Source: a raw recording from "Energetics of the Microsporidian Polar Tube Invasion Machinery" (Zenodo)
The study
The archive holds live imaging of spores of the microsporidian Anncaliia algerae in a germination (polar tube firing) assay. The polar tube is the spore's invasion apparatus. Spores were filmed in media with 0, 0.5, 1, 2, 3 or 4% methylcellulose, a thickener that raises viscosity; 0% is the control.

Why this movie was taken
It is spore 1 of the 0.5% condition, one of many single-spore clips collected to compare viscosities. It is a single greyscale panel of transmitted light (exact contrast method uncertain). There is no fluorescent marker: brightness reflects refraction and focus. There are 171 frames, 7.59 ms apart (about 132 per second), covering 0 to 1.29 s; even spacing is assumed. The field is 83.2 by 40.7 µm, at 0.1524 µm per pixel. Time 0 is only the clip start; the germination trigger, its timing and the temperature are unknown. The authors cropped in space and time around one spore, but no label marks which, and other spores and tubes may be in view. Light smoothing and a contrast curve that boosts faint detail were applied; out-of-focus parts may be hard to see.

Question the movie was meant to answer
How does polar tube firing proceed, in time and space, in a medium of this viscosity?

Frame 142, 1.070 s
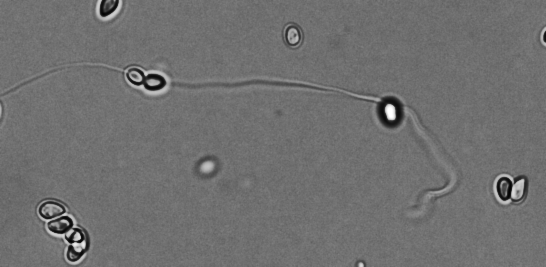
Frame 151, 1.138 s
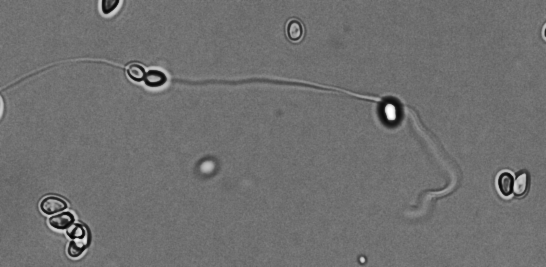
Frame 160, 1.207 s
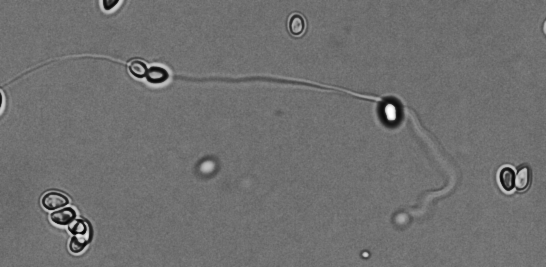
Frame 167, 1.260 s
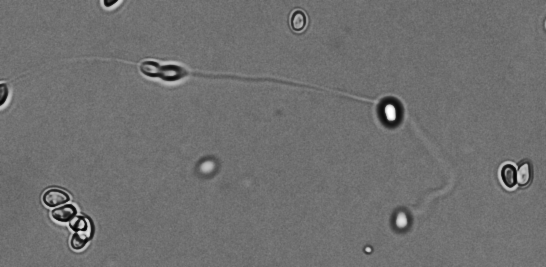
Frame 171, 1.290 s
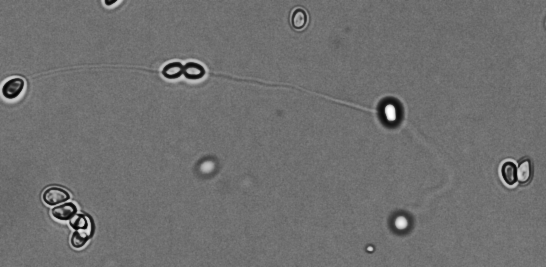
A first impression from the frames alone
The polar tube fades and shortens as cargo leaves, pulling its own spore forward by about 5 µm. Seen: a rounded body appears at the tip at about 1.207 s. The tube then loses contrast, even at the stationary hook beside a neighbour whose contrast does not change. The spore pair moves about 5 µm along the tube toward that neighbour, peaking near 190 µm/s and then slowing. Known: tube shortening after cargo exit has been reported. Inference: the loaded tube is distended and stretched and recoils as pressure falls. The decaying speed looks like stored tension relaxing against drag, so the viscous medium could be used to estimate the force in the tube. Retraction of tube into the emptied spore is an alternative.

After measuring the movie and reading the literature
Emptied invasion tube shortens and tows its spore
In all four clips where a microsporidian parasite's contents left the tip of its fired tube and its spore could be followed, the tube then shortened and drew the spore forward within about a tenth of a second, by about 1 to 8 micrometres.

A microsporidian spore infects by firing a long thin tube and sending its contents, the sporoplasm, through it. Tests that would settle the cause (beads on the wall, depth imaging, tube width, pressure, other viscosities) could not be run.

What is seen: in the main clip the sporoplasm appears at the tip at 1.207 s. Over the next 83 ms the tube fades, and the spore with its attached neighbour moves 5.0 um. The path to a stationary second spore falls from 31.6 to 26.0 um, while the hook beyond keeps its length.

A pull follows exit in 4 of 4 clips where the spore can be followed, all in 0.5% methylcellulose: 5.0 um here, 8.0 um in spore 9, 1.2 um in spore 8, and in spore 3 the two ends of a floating tube approach by about 7 um against the flow. In the one clip without exit the spore moves less than 0.1 um, but the medium there also differs.

The first reader saw speed decaying from the start. Instead the main spore creeps, jumps, then slows. Spore 9 does the same; spores 8 and 3 show no clear creep and jump. Release of a stuck spore could make the jump.

Could the tube re-enter the spore or slip past its neighbour? In the main clip, bends near the spore travel with it and bends nearer the anchor move less, which favours shortening along the tube. Evidence against this is real: the spore tip moves 4-6 px less than its nearest bends, the slow stage shows no such pattern, and in spore 8 the nearest bend comes closer to the spore. These rivals are less likely, not excluded. Depth tilt would need about 18 um in the main clip while spores stay in focus.

Fading is weaker evidence. Fixed neighbours and bystander tubes hold their contrast, but one tube without exit also dims slowly, and one dims before exit.

The source paper measures extension and, by keyword search, does not mention shortening. The nearest opened paper, Jaroenlak 2020, already reports shortening after cargo release, 24% in E. hellem but 3% in A. algerae. Loaded and empty tubes of another species differ in width, and recoil has been proposed. What is left is the larger, quicker shortening in these few A. algerae events and the towing of the spore. Elastic recoil from falling pressure is plausible and untested, and a force estimate from these clips would not be secure.

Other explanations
1. Tube retracts into the emptied spore: about 10%. For: unshortened hook; nearest bend comes closer in spore 8. Against: in the main clip the nearest bends travel with the spore while bends converge.
2. Tube slides past the neighbour in the main clip: about 5%. For: near-uniform bend movement in the slow stage. Against: movement falls towards zero near the neighbour overall, and hook and sporoplasm barely move.
3. Tilt in depth: about 2%. It would need about 18 um of depth change in the main clip while spores keep sharp outlines. Some local tilt near the neighbour is likely.
4. Fading is only focus or movement in depth: about 15%. Against: neighbour and bystander tubes hold contrast (spore 8 spent tube SD 7.7-8.0; 4% bystander 6.4-7.0). For: 0% spore 13 tube falls from 15.4 to 10.6 without exit, spore 3 tube was already fading before exit (10.9 to 8.8), and the older spent tube in the main clip fades when it moves.
5. Jet or flow moves the spore: about 2%. In spore 3 both ends converge and the spore goes against the flow.
6. For the jump only: the spore is briefly stuck to glass and breaks free. Not tested and not excluded; perhaps 40%.

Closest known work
- Nearest: PMC7526891 (Jaroenlak 2020, opened by passage). Tube shortens after cargo ejection, measured 3 s later: E. hellem 24%, A. algerae only 3%, E. intestinalis 5% (n=20 each). In E. hellem it is spread along the tube, not retraction into the spore. SAME: shortening after cargo release. LEFT AS NEW: larger shortening in A. algerae here (about 12% of the traced tube in the main clip, about 17% and 13% in spores 9 and 3) within 0.12 s, and towing of the spore, which the passages found do not mention. Different medium, reference lengths and few events, so not a contradiction.
- PMC10931468 (opened by passage): V. necatrix, loaded tubes wide and thin-walled, empty tubes narrower and thick-walled; recoil proposed from static images.
- PMC10468886 (review, opened by passage): elastic tube, rapid shortening on sporoplasm release.
- Frixione 1992: cited in PMC7526891 for a similar observation in A. algerae; not opened, and may already contain this.

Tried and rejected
- Template tracking of spore 8 first locked on the touching, unmoved spore (0.00-0.04 um). Redone on the firing spore: 1.2 um. The first result serves as a stationary control.
- Spore 8 whole contour: path search unreliable near the anchor cluster (one value jumps to 22.3 um), so only spore movement, chord and bend-to-bend arc are used.
- Two stages as a general rule: dropped. Spore 8 is fastest within about two frames of moving and then slows; spore 3 rises and falls without a sharp jump.
- Force from drag: not attempted; a second spore and tube are towed, adhesion is unknown and the peak is blurred.
- Viscosity dependence: not testable here.
- Projection, averaging, excerpting: projection could change lengths but would need about 18 um of depth in the main clip; light smoothing is far below the movement; the contrast curve distorts fade size, not position. Clips end soon after exit, so movement is incomplete in the main clip and spore 9, and the authors' selection of clips could favour such events.

